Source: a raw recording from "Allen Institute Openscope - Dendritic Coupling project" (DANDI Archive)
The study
Awake head-fixed mice, free to run on a wheel, are habituated to Gabor-patch sequences and natural movies whose patterns are violated in later sessions. The collection was made to ask whether coupling between apical dendrites and cell bodies of pyramidal neurons depends on how well visual input matches predictions.

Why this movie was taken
It is one recording of many, not chosen for its content, and may be uneventful. Female mouse 621603 (Rbp4-Cre;Camk2a-tTA;Ai93, 161 days), lateromedial visual area; layer 5 pyramidal neurons express GCaMP6f (brighter when calcium rises). Two-photon planes recorded simultaneously: left, nominal 30 µm, aimed at apical dendrites; right, nominal 345 µm, aimed at cell bodies. A bright cell can ghost at the same spot in the other panel (crosstalk). Contrast is fixed separately per panel, with a much narrower raw range on the left. Data were motion-corrected and denoised by the authors; 3 raw frames (10.7 Hz) averaged per frame, about 0.28 s apart, 0 to 44.41 s. No scale given; orientation may be rotated or mirrored. Forward movies: 'worms' 0.7-9.7 s, 'flower' 10.7-19.7 s, 'worms' 20.7-29.7 s, 'Touch of Evil' 30.7-39.8 s and from 40.8 s to the end; blank screen between. Recorded running speed is 0 throughout.

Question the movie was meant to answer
How does calcium signal in each plane vary over time during familiar natural movies, and how do the two planes relate?

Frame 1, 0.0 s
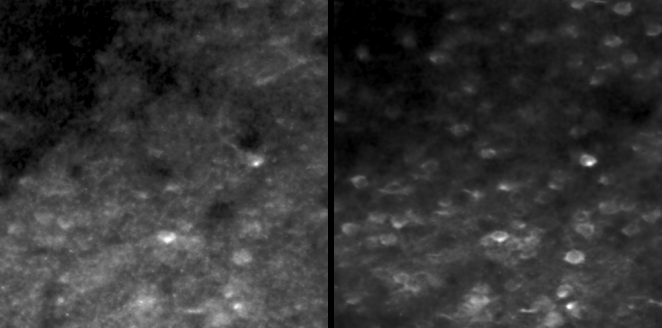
Layer 5 pyramidal neurons in higher visual cortex span most of the cortical depth: the cell body sits deep and sends an apical dendrite up to a tuft near the surface. In general, feedforward input tends to reach the basal and perisomatic region, while the tuft receives much of the feedback from other areas. Spikes can propagate back up the trunk, and strong tuft input can trigger dendritic calcium spikes, so the two compartments may act together or separately. GCaMP6f reports calcium entry in both, lagging and outlasting the spikes. The experiment asks how these signals vary while a stationary mouse watches familiar movies.

At this moment, just before the first movie, many deep somata are visible as rings, because the indicator is largely kept out of the nucleus. Most are dim, and a few are much brighter, but one frame cannot separate recent firing from high resting calcium or strong expression. The superficial plane shows a fine, mottled neuropil, probably intermingled tuft branches, with dark gaps that may be blood vessels. Its brightest cell-like spots match bright somata at the same positions below, so they are best read as crosstalk rather than active dendrites. Both planes are dim toward the same corner, perhaps from shading or weaker expression.

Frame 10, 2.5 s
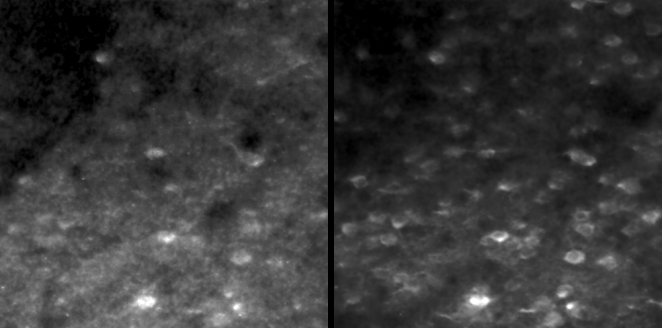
Individual layer 5 neurons are firing in brief bouts, some overlapping and others staggered. One central soma brightens from about 0.6 s, peaks between 1.1 and 1.7 s, then falls by 2.5 s, as expected if a short spike burst loads the cell with calcium and firing then slows. The soma beside the superficial dark gap peaks with it at 1.4-1.7 s, and an elongated process or cell edge lights up at 1.7 s and is mostly dim by 2.5 s, so a few separate cells may share some drive. By 2.5 s another deep soma has turned on, along with several weaker ones. The round, bright soma nearby stays steady, so its brightness probably reflects strong expression or high resting calcium.

The first movie began at 0.7 s, but a single presentation cannot tell visual drive from spontaneous firing.

Most superficial flashes copy deep somata in place and time, supporting crosstalk. One superficial spot strengthens without a clear rise in the soma below, so it might be local. The surrounding tuft neuropil brightens by about a tenth between 1.1 and 2.0 s, as does the deep neuropil slightly, so weak activity may be shared across both planes.

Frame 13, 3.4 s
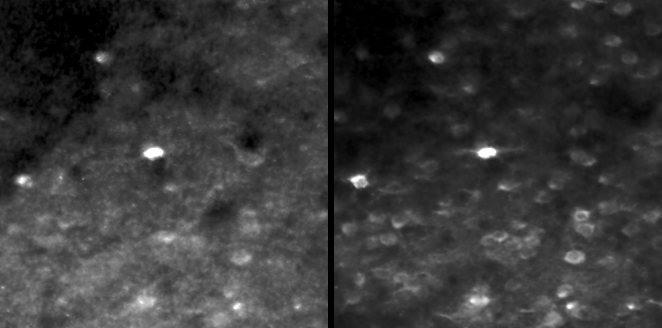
Firing passes to a different set of layer 5 neurons, each on its own schedule. The bright soma near the deep edge of the field peaks at about 2.8 s and then fades, as calcium is cleared and indicator fluorescence decays. A soma in the dim region jumps at 2.8 s and is declining by 3.4 s. A soma at the side of the field rises by 3.1 s and stays high. Another central soma, not the one active at 1.1-1.7 s, climbs from 3.1 s to its brightest yet at 3.4 s. Such steep rises probably reflect spike bursts. Thin processes on both sides of this soma brighten with it, so calcium is probably also entering its proximal, likely basal, dendrites.

These somata reappear superficially with matching timing, which strengthens the crosstalk reading. The superficial spot that had strengthened by 2.5 s lies over the newly bursting central soma, so it is probably that cell's ghost, perhaps spread forward in time by the denoising, rather than local tuft activity. The spot beside the dark gap fades together with the soma at the same position, so it also may be crosstalk. The tuft neuropil changes little here, giving no clear evidence of a strong shared apical event.

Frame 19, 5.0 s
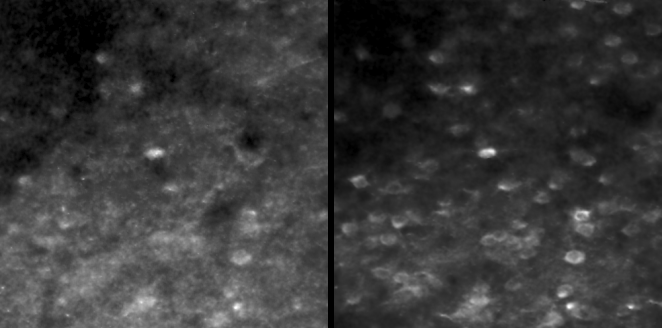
The neurons that fired around 3.4 s are recovering while others start their own bouts. The side soma loses most of its signal by 3.9 s, but the central soma stays very bright until about 4.2 s and is still elevated at 5.0 s. That slow fall suggests a larger calcium load or continued spiking, although clipped brightness hides its early decay. Its flanking processes fade sooner, perhaps because thin dendrites, with more membrane per volume, clear calcium faster.

Meanwhile an elongated soma flares briefly, peaking at 4.5 s, and two neighbours in the dim region climb together from about 4.5 s. A ring-shaped soma jumps at 5.0 s, after the cell beside it peaked near 4.2 s. Even adjacent neurons therefore need not fire together.

Most superficial spots still follow deep somata. A faint beaded strand near a dark gap strengthens at 3.9-4.2 s without a matching strand below, possibly local tuft activity.

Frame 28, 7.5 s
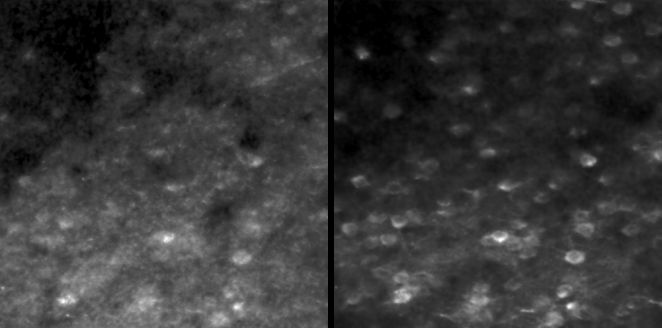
Layer 5 firing moves from scattered single cells, through a quieter stretch, to a near-simultaneous recruitment of several neurons. The ring-shaped soma that jumped at 5.0 s is dim again by 5.6 s, while the central soma that fired at 3.4 s decays more slowly, nearing its resting level by about 6.7 s, consistent with its larger calcium load. At 5.6 s a round soma in the dim region and a tapered soma near the centre brighten steeply together, then fade. A neighbour of the tapered cell peaks only around 6.1 s, so nearby cells again keep separate timing.

Activity looks sparse at 6.7 s. By 7.5 s the central soma of the 1.1-1.7 s bout, a clustered soma, another toward the deep-plane edge and one beside the superficial dark gap have risen sharply, while a soma in the dim corner was already rising at 7.3 s. The first central soma and the dark-gap soma also peaked together at 1.4-1.7 s, which hints at shared input. A feature of the movie could align them, but so could ongoing network activity or chance.

Most new superficial spots mirror these somata, and the tuft neuropil shows no matching rise.

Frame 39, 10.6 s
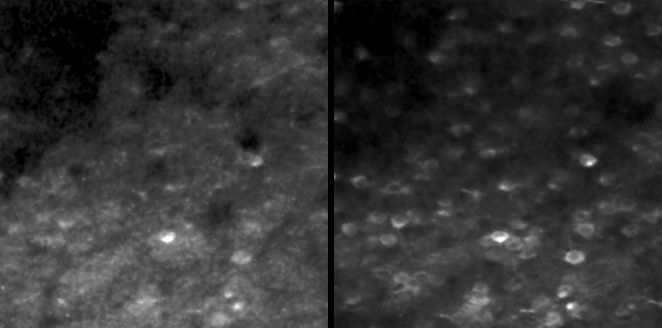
The neurons recruited together near 7.5 s now recover at different rates, and two of them fire again around the movie's end. The clustered soma loses most of its signal by 8.1 s and the edge soma by about 8.7 s, whereas the one in the dim corner stays elevated to about 8.9 s, probably from a larger calcium load or continued spikes.

The central soma of the first bout dims by 8.7 s, then climbs from 9.8 s and is still rising at 10.6 s. The dark-gap soma rises beside it in time, from about 9.5 s to a plateau by 9.8 s, so these two separate cells again share their timing. A cup-shaped soma and another above it flare at 10.1 s and are fading by 10.6 s. The movie ended at 9.7 s: most of these rises could be offset responses or spontaneous bouts, but the dark-gap soma started slightly too early for offset to have triggered it.

Superficially, the central spot repeats its soma's dip and rebound, again favouring crosstalk. A thin, straight process with no deep counterpart fades by 10.6 s, plausibly a tuft branch. The surrounding neuropil dims by about a tenth from 8.7 s, before the blank, so weaker input is likelier than loss of screen light.

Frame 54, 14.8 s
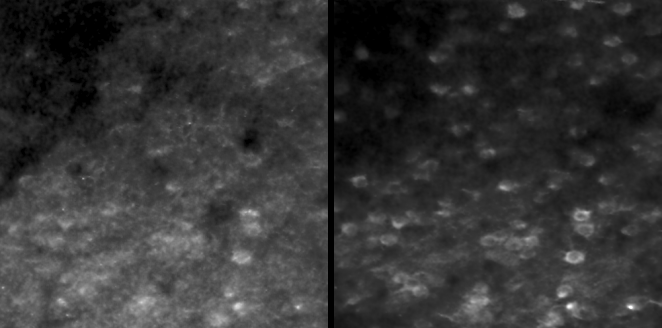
Layer 5 activity runs down into a quiet stretch, then a new, scattered set of neurons switches on. The central soma's bout peaks near 11.2 s, with a short stub beneath it bright too, probably a proximal process. Its calcium signal then falls close to its neighbours' level by 12.8 s. Because this rise began in the blank, the "flower" movie, which starts at 10.7 s, cannot have triggered it. The soma beside the dark gap fires once more at 11.5 s, together with a small cell whose attached process lights up, and both fade by about 12.6 s. Two others in the dim region flare only briefly.

Few somata stand out at 13.4-14.0 s. By 14.8 s a ring-shaped soma brightens while the cell touching it barely changes, along with two near neighbours in the dim region and cells near opposite field edges. The ring, the dim-region pair and one edge cell also brightened near 5.0 s, both times a little over 4 s into a movie. Because the two movies differ, a recurring timing signal or slow network drive may fit better than one shared picture, though chance remains possible.

Most new superficial spots match these somata, again favouring crosstalk; the tuft neuropil edges up only slightly.

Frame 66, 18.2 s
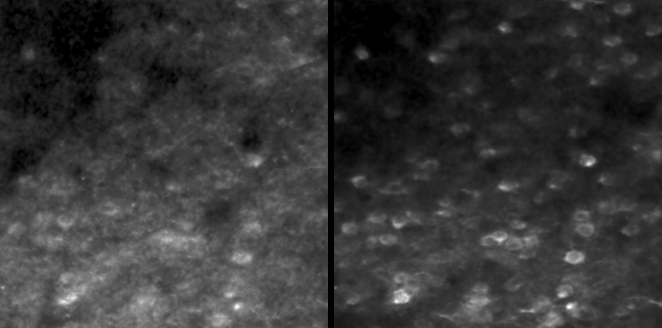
The layer 5 neurons that switched on around 14.8 s finish their bouts, and after a sparse stretch a different group takes over, still within "flower". The ring-shaped soma brightens further to a peak at 15.1 s but is near its neighbours' level by 15.9 s, as expected if a short spike burst ends and GCaMP6f fluorescence decays quickly. The cells near opposite field edges fade over the same time. A soma in the dim corner then jumps at 15.9 s and decays more slowly, perhaps from continued spiking or a larger calcium load.

Few new cells join until 17.6 s, when the soma beside the superficial dark gap and the central soma of the earlier bouts rise together; both are already fading at 18.2 s, when the clustered soma peaks and two in the dim region brighten. The same central, dark-gap and clustered somata rose at 7.5 s, also about 7 s into a movie. A repeated grouping at the same delay into different movies suggests shared network input or timing within the sequence more than a specific picture, but two occurrences could still coincide.

The main superficial spots copy these somata, including their timing, so crosstalk remains likely; the tuft neuropil drifts up only slowly.

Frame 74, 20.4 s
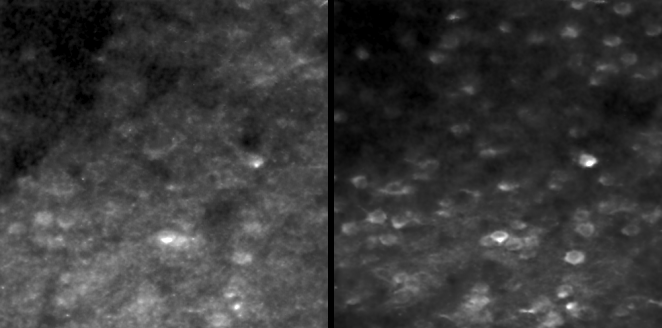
Layer 5 activity thins out late in "flower", and then several neurons start new bouts around its end. The clustered soma that flared at 18.2 s loses most of its signal by 18.4 s, a fall that suggests a brief spike burst. The soma beside the superficial dark gap instead brightens again at 19.3-19.6 s, probably through renewed spiking. This rise begins before the movie ends at 19.7 s, so it cannot be an offset response.

In the blank, the central soma jumps by 20.1 s and is brighter still at 20.4 s, so it and the dark-gap soma are once more active together, as around the end of "worms". A rounded soma also brightens, with a thin process attached that is probably a dendrite filling with calcium, as do a few cells in the dim region. Offset drive may add to the later rises, but a recurring internal bout is an alternative.

The main superficial spots again copy these somata. A curved strand strengthens from 19.6 s while the structure at its deep position stays steady, plausibly a locally active tuft branch. The tuft neuropil also begins to brighten from 20.1 s, together with the deep neuropil and by more than the somatic ghosts' leakage would predict, so part of it may be genuine shared activity.

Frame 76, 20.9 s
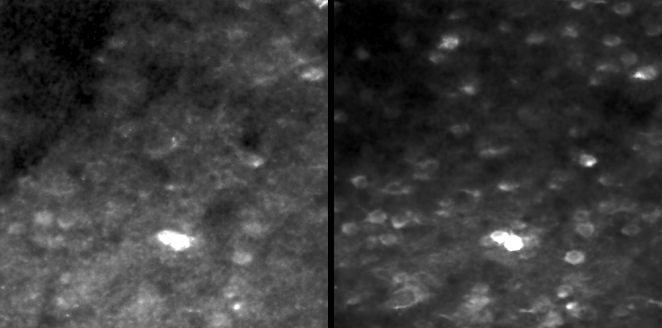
Two touching layer 5 neurons in the central cluster now reach high calcium together, but they started separately. The first was already bright in the blank; its neighbour rises modestly at 20.7 s, then overtakes it by 20.9 s. So steep a rise probably reflects a spike burst, although clipped brightness hides the peaks. A soma near the side of the field and one in the dim region also climb from 20.7 s, while the soma beside the superficial dark gap decays.

The second "worms" showing starts at 20.7 s, so onset drive could recruit the later cells. Averaging leaves their start too uncertain to exclude spontaneous firing, and the first soma's earlier rise cannot be an onset response.

Superficially, the central spot spreads just as the second soma joins, and the side soma's spot appears with it, strong support for crosstalk. The curved strand's tip brightens without a clear deep counterpart, plausibly local tuft calcium. The wider neuropil has also risen, peaking at 20.7 s about a tenth above its level a second earlier, in step with the deep neuropil. That is a weak shared signal, and it was already climbing in the blank.

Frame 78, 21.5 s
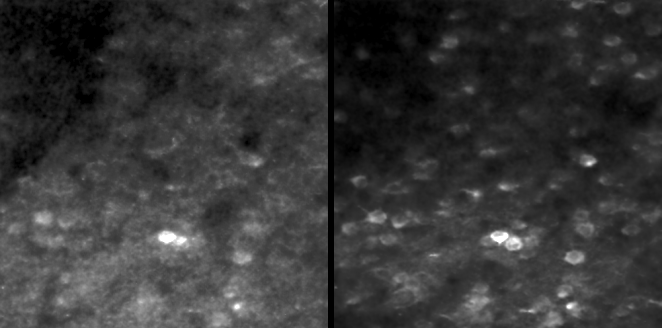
The two touching layer 5 neurons recover at different rates, so their shared high calcium did not mean shared timing. The second soma, last to rise, falls fastest: its dark nucleus just begins to show at 21.2 s, and a clear cytoplasmic ring is back by 21.5 s, suggesting a short spike burst. The first stays brighter despite starting earlier, probably through continued spiking or a larger calcium load. The side soma and the one in the dim region that rose around movie onset also fade, so any onset drive was brief.

Meanwhile a soma with a thin process and a small tapered cell brighten by 21.2 s and remain raised. A short, thin process strengthens to 21.5 s with no soma obvious beside it, probably a dendrite of a neuron outside the plane.

Superficially, the central spot resolves into two unequal parts matching the somata, and the side spot fades with its soma, again favouring crosstalk. The curved strand's tip dims, consistent with brief local tuft calcium. The neuropil falls back to its earlier level in both planes, so its rise around movie onset was as brief as the cells' bouts.

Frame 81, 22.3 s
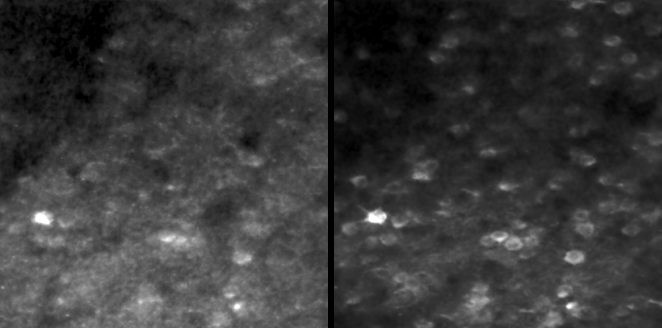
One layer 5 neuron now fires a strong bout while the central pair finishes recovering. Its soma is only moderately bright through 21.8 s, fills with signal by 22.1 s and is slightly dimmer at 22.3 s. So abrupt a calcium rise probably reflects a spike burst. Thin processes leaving the soma brighten with it, so calcium probably also enters its proximal dendrites. The same cell stayed flat at the equivalent point of the first "worms" showing, about 2.1 s, so the movie does not drive this bout reliably.

In the central pair, the longer-lasting soma dims steeply until both show clear rings. The soma beside the superficial dark gap and the tapered cell also fade, and the short process vanishes by 22.1 s, indicating a brief calcium event. Another soma starts brightening by 22.3 s.

Superficially, the new flash and the central decay match the somata, again favouring crosstalk. The curved strand, plausibly tuft, dims by 22.1 s. The wider neuropil brightens by nearly a tenth from 21.5 to 22.3 s, spread over the field rather than around the bursting cell, so it cannot be assigned to that neuron.

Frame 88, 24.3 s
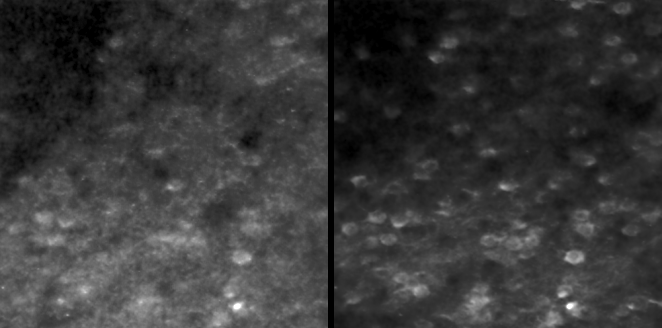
The strongly bursting layer 5 neuron recovers, and the field settles into sparse activity with brief, separate bouts. Its soma dims steeply through 22.6 and 22.9 s and is near its neighbours' level by 23.5 s, consistent with a short burst and normal calcium clearance. In the central pair, the second soma fires again, brightening at 22.6 s and fading by 22.9 s while its partner dims, so touching cells again keep separate timing.

A soma in the dim region then jumps at 22.9 s and is low by 23.7 s; it is the one that also rose around movie onset at 20.9 s. A soma there jumped at the equivalent point of the first "worms" showing, about 2.8 s, but that was an adjacent cell, which stays dim now, so this is not a repeated single-cell response. The bright soma near the deep edge flares at 23.7 s, and one in a loose cluster rises by 24.3 s.

The main superficial flashes copy these somata, favouring crosstalk. By 24.3 s a thin oblique strand and a nearby spot strengthen without a comparable rise below, plausibly local tuft calcium.

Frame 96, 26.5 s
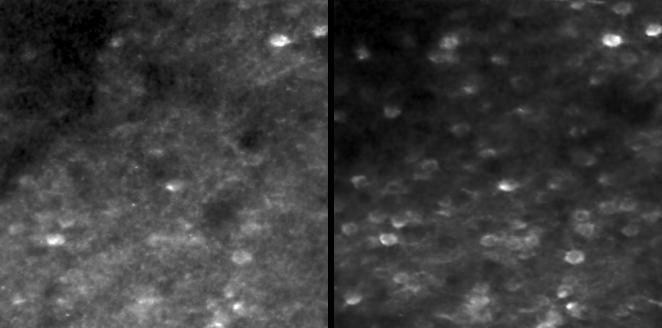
Layer 5 neurons fire in a short sequence that repeats the first "worms" showing, followed by a broader recruitment. A ring-shaped soma jumps at 25.1 s and is fading by 25.4 s. A round soma in the dim region and a tapered central soma then climb from 25.4 s and peak together at 25.7 s, the central one decaying more slowly. By position and shape these are the same cells that rose in this order at 5.0 and 5.6 s, at matching movie times. That favours time-locked responses, but the ring also fired at 15.1 s, 4.4 s into "flower", with the other two silent. Its timing therefore follows the delay since movie onset, or a rhythm near 10 s, rather than "worms" content.

By 26.5 s two somata near one edge of the dim region, one on the opposite side of the field and a few weaker ones have brightened, probably through spike bursts. The earlier group recruitment came about a second later in movie time, so this one may not be stimulus-locked.

Most new superficial spots mirror these somata, favouring crosstalk. The oblique strand becomes less distinct. The neuropil brightens slightly in both planes as the group fires, a weak shared rise.

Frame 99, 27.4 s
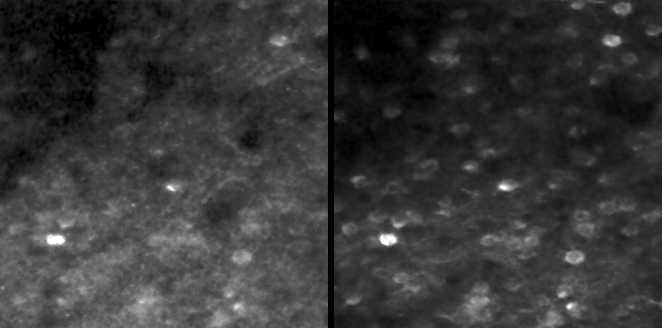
The broad recruitment near 26.5 s narrows to one strong bout, as the soma at the side of the field fires on while most of the others recover. Its calcium signal jumps at 26.8 s, obscuring the darker nucleus, stays near maximum at 27.1 s and only starts to ease by 27.4 s. Such a plateau suggests continued spiking, although clipped brightness could hide an earlier fall.

Of the two somata near the edge of the dim region, the larger peaks at 26.8 s and then dims. The other fades more completely, as do a pair of touching cells across the field and the soma near the deep edge. Meanwhile the tapered central soma brightens a second time at 26.8 s, a small soma beside it turns on, and a ring-shaped neighbour of the fading pair brightens by 27.4 s. This is close to the movie time of the first showing's recruitment at 7.5 s, but no comparable group is clear yet.

The main superficial spots follow these somata up and down, again favouring crosstalk. A faint oblique strand persists while the nearby soma's spot fades, plausibly tuft. The neuropil falls by about a tenth by 27.4 s in both planes, following the end of the wider recruitment rather than the one soma still firing.

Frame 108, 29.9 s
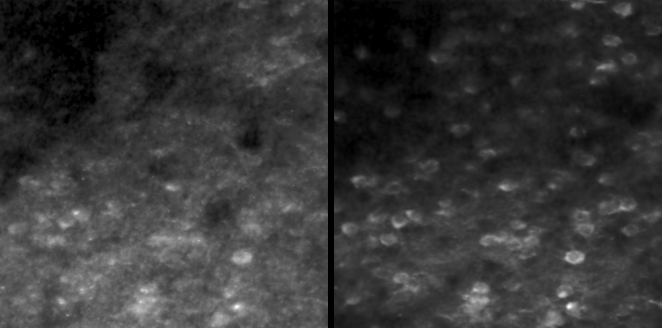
Layer 5 activity thins as the side soma recovers from its strong bout, then a few other neurons start weaker bouts around the end of "worms". The side soma's calcium signal drops steeply by 27.9 s and its dark nucleus reappears, then it reaches its neighbours' level near 29.0 s. This smooth decay suggests that spiking has largely stopped and calcium is being cleared. The small central soma fades by 28.2 s, while the brighter elongated one beside it declines more slowly. No group recruitment like that at 7.5 s appears at the equivalent time, and the dark-gap soma, active around the ends of the two previous movies, stays silent while its central partner rises only weakly. The late-movie group is therefore not reliably driven.

By 29.6 s an elongated soma in the dim region and two adjacent cells across the field have brightened. Because the movie ends at 29.7 s, these rises cannot be offset responses. A clustered soma brightens only by 29.9 s, so offset drive is possible there, but so is spontaneous firing.

Superficial spots follow the side soma's decay and the new rises, favouring crosstalk. The oblique strand persists while the deep plane there stays dim, plausibly tuft; the neuropil stays near its lower level.

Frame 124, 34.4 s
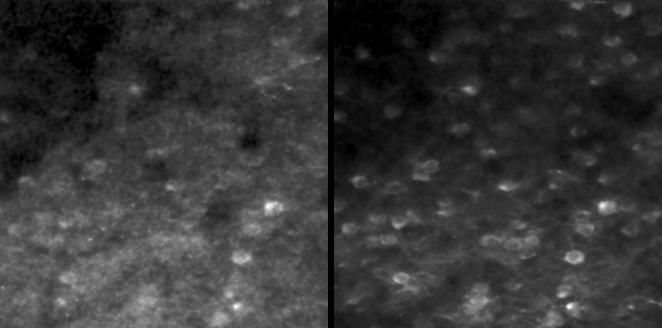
Layer 5 activity moves from strong bouts that start in the blank, through a quieter stretch, to new, isolated bouts. One soma of a touching pair and another in the loose cluster near the deep edge rise by 30.2 s and are intensely bright at 30.4 s, probably from spike bursts, just before "Touch of Evil" starts at 30.7 s. Movie onset therefore cannot have started them. The clustered soma dims by 31.3 s, while the other decays until 32.1 s, suggesting a larger calcium load or longer spiking.

A ring-shaped soma flares at 32.1 s. A soma in the dim region then brightens by 33.5 s with a beaded process, probably a dendrite sharing its calcium rise; the process then fades while the soma stays bright. By 34.4 s a soma across the field jumps.

The main superficial flashes match these somata, favouring crosstalk. A short beaded strand appears at 34.4 s above dim deep tissue, plausibly local tuft calcium. The wider neuropil dims slowly to 33.0 s and then recovers, with no rise tied to the strongest bouts.

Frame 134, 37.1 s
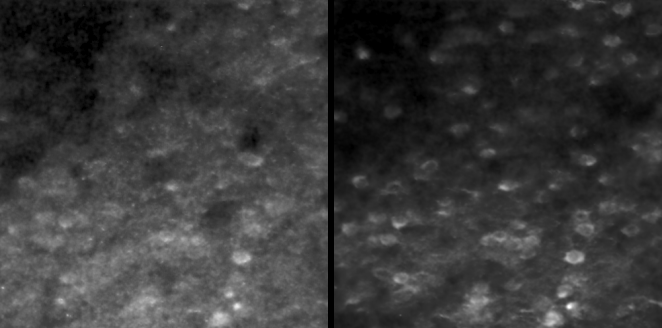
Several layer 5 neurons join a short, loosely ordered burst of activity, after which the field is sparse until new bouts begin. By 34.9 s a ring-shaped soma and another next to the fading 34.4 s cell flare, probably through spike bursts; both are much dimmer by 35.8 s. The second is the ring that fired at 5.0, 15.1 and 25.1 s, so it has now fired 4.2-4.4 s into all four showings, of three different movies. The round soma in the dim region and the tapered central one follow, peaking near 35.2 s; these are the pair that followed the ring in both "worms" showings. Their order is thus not exclusive to one movie. A signal tied to time since onset, or a network rhythm near 10 s, fits better than a shared picture.

A soma near the deep edge then flares alone at 36.3 s and decays. By 37.1 s the dark-gap soma and a few dim-region cells are rising.

Superficial flashes even repeat a soma's ring shape, strong support for crosstalk. The beaded strand fades by 35.2 s, consistent with brief tuft calcium. The neuropil rises a little with the burst and is climbing again by 37.1 s, a weak change spread across the field.

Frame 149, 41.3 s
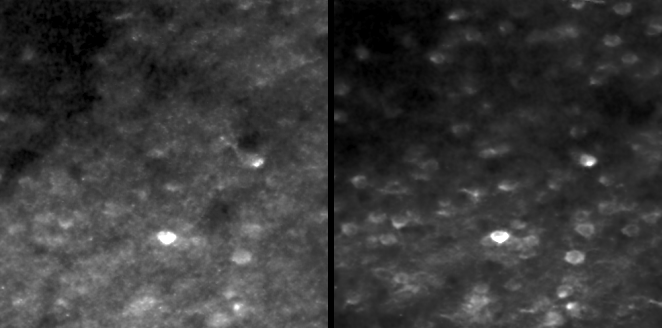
Two separate neurons, one in the central cluster and one beside the dark gap, fire repeated bouts together around the end of "Touch of Evil". The central soma flares by 38.0 s, falls back to a faint ring by 39.1 s, then is bright again at 39.9 s, stays high through the blank and is brightest at 41.3 s. The dark-gap soma peaks at 38.0-38.3 s, 39.7-39.9 s and again by 41.3 s. The same two were active together late in and after the first "worms" and "flower", which points to shared input that returns near movie ends, though not after the second "worms". The second rise precedes the restart at 40.8 s, so onset cannot have started it, though onset might add to the last step. It starts by 39.7 s, too early for an offset response. Dim-region somata fire brief, staggered bouts. By 41.3 s a small cell and its attached process, probably a dendrite, brighten too.

Superficially, the central spot repeats the soma's flash, dip and rebound, again favouring crosstalk. A thin process beside the dark gap strengthens from 38.5 s, and its tip flares at 41.1 s without a deep counterpart, plausibly tuft calcium. The neuropil reaches its highest level of the recording at 38.0 s, as both somata fire, a weak shared rise across the field.

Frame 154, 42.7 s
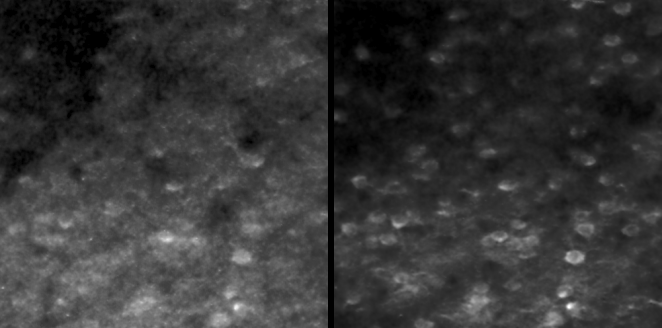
The two strongest layer 5 bouts now end, with firing probably slowing enough for calcium clearance to dominate. The central soma stays intense to 41.6 s, then dims steadily until a faint ring remains at 42.7 s. The dark-gap soma falls over the same period, and the small cell with its attached process also fades. A restart of the movie therefore does not sustain these bouts.

Meanwhile a mottled soma in the dim region and one at the deep-plane edge turn on at 42.2 s and are fading by 42.7 s, suggesting short spike bursts. A soma flared at the equivalent point of the first showing, 32.1 s, but it was the mottled cell's neighbour, which stays quiet now, so this is not a repeated response.

Superficially, the central and dark-gap spots decay with their somata, again favouring crosstalk. The thin process, plausibly tuft, loses its bright tip by 41.9 s and persists faintly. Its decay roughly parallels the dark-gap soma's, but the tip did not flare during that soma's earlier bouts, so there is little sign of a fixed coupling between them. The neuropil dims in both planes as the bouts end.

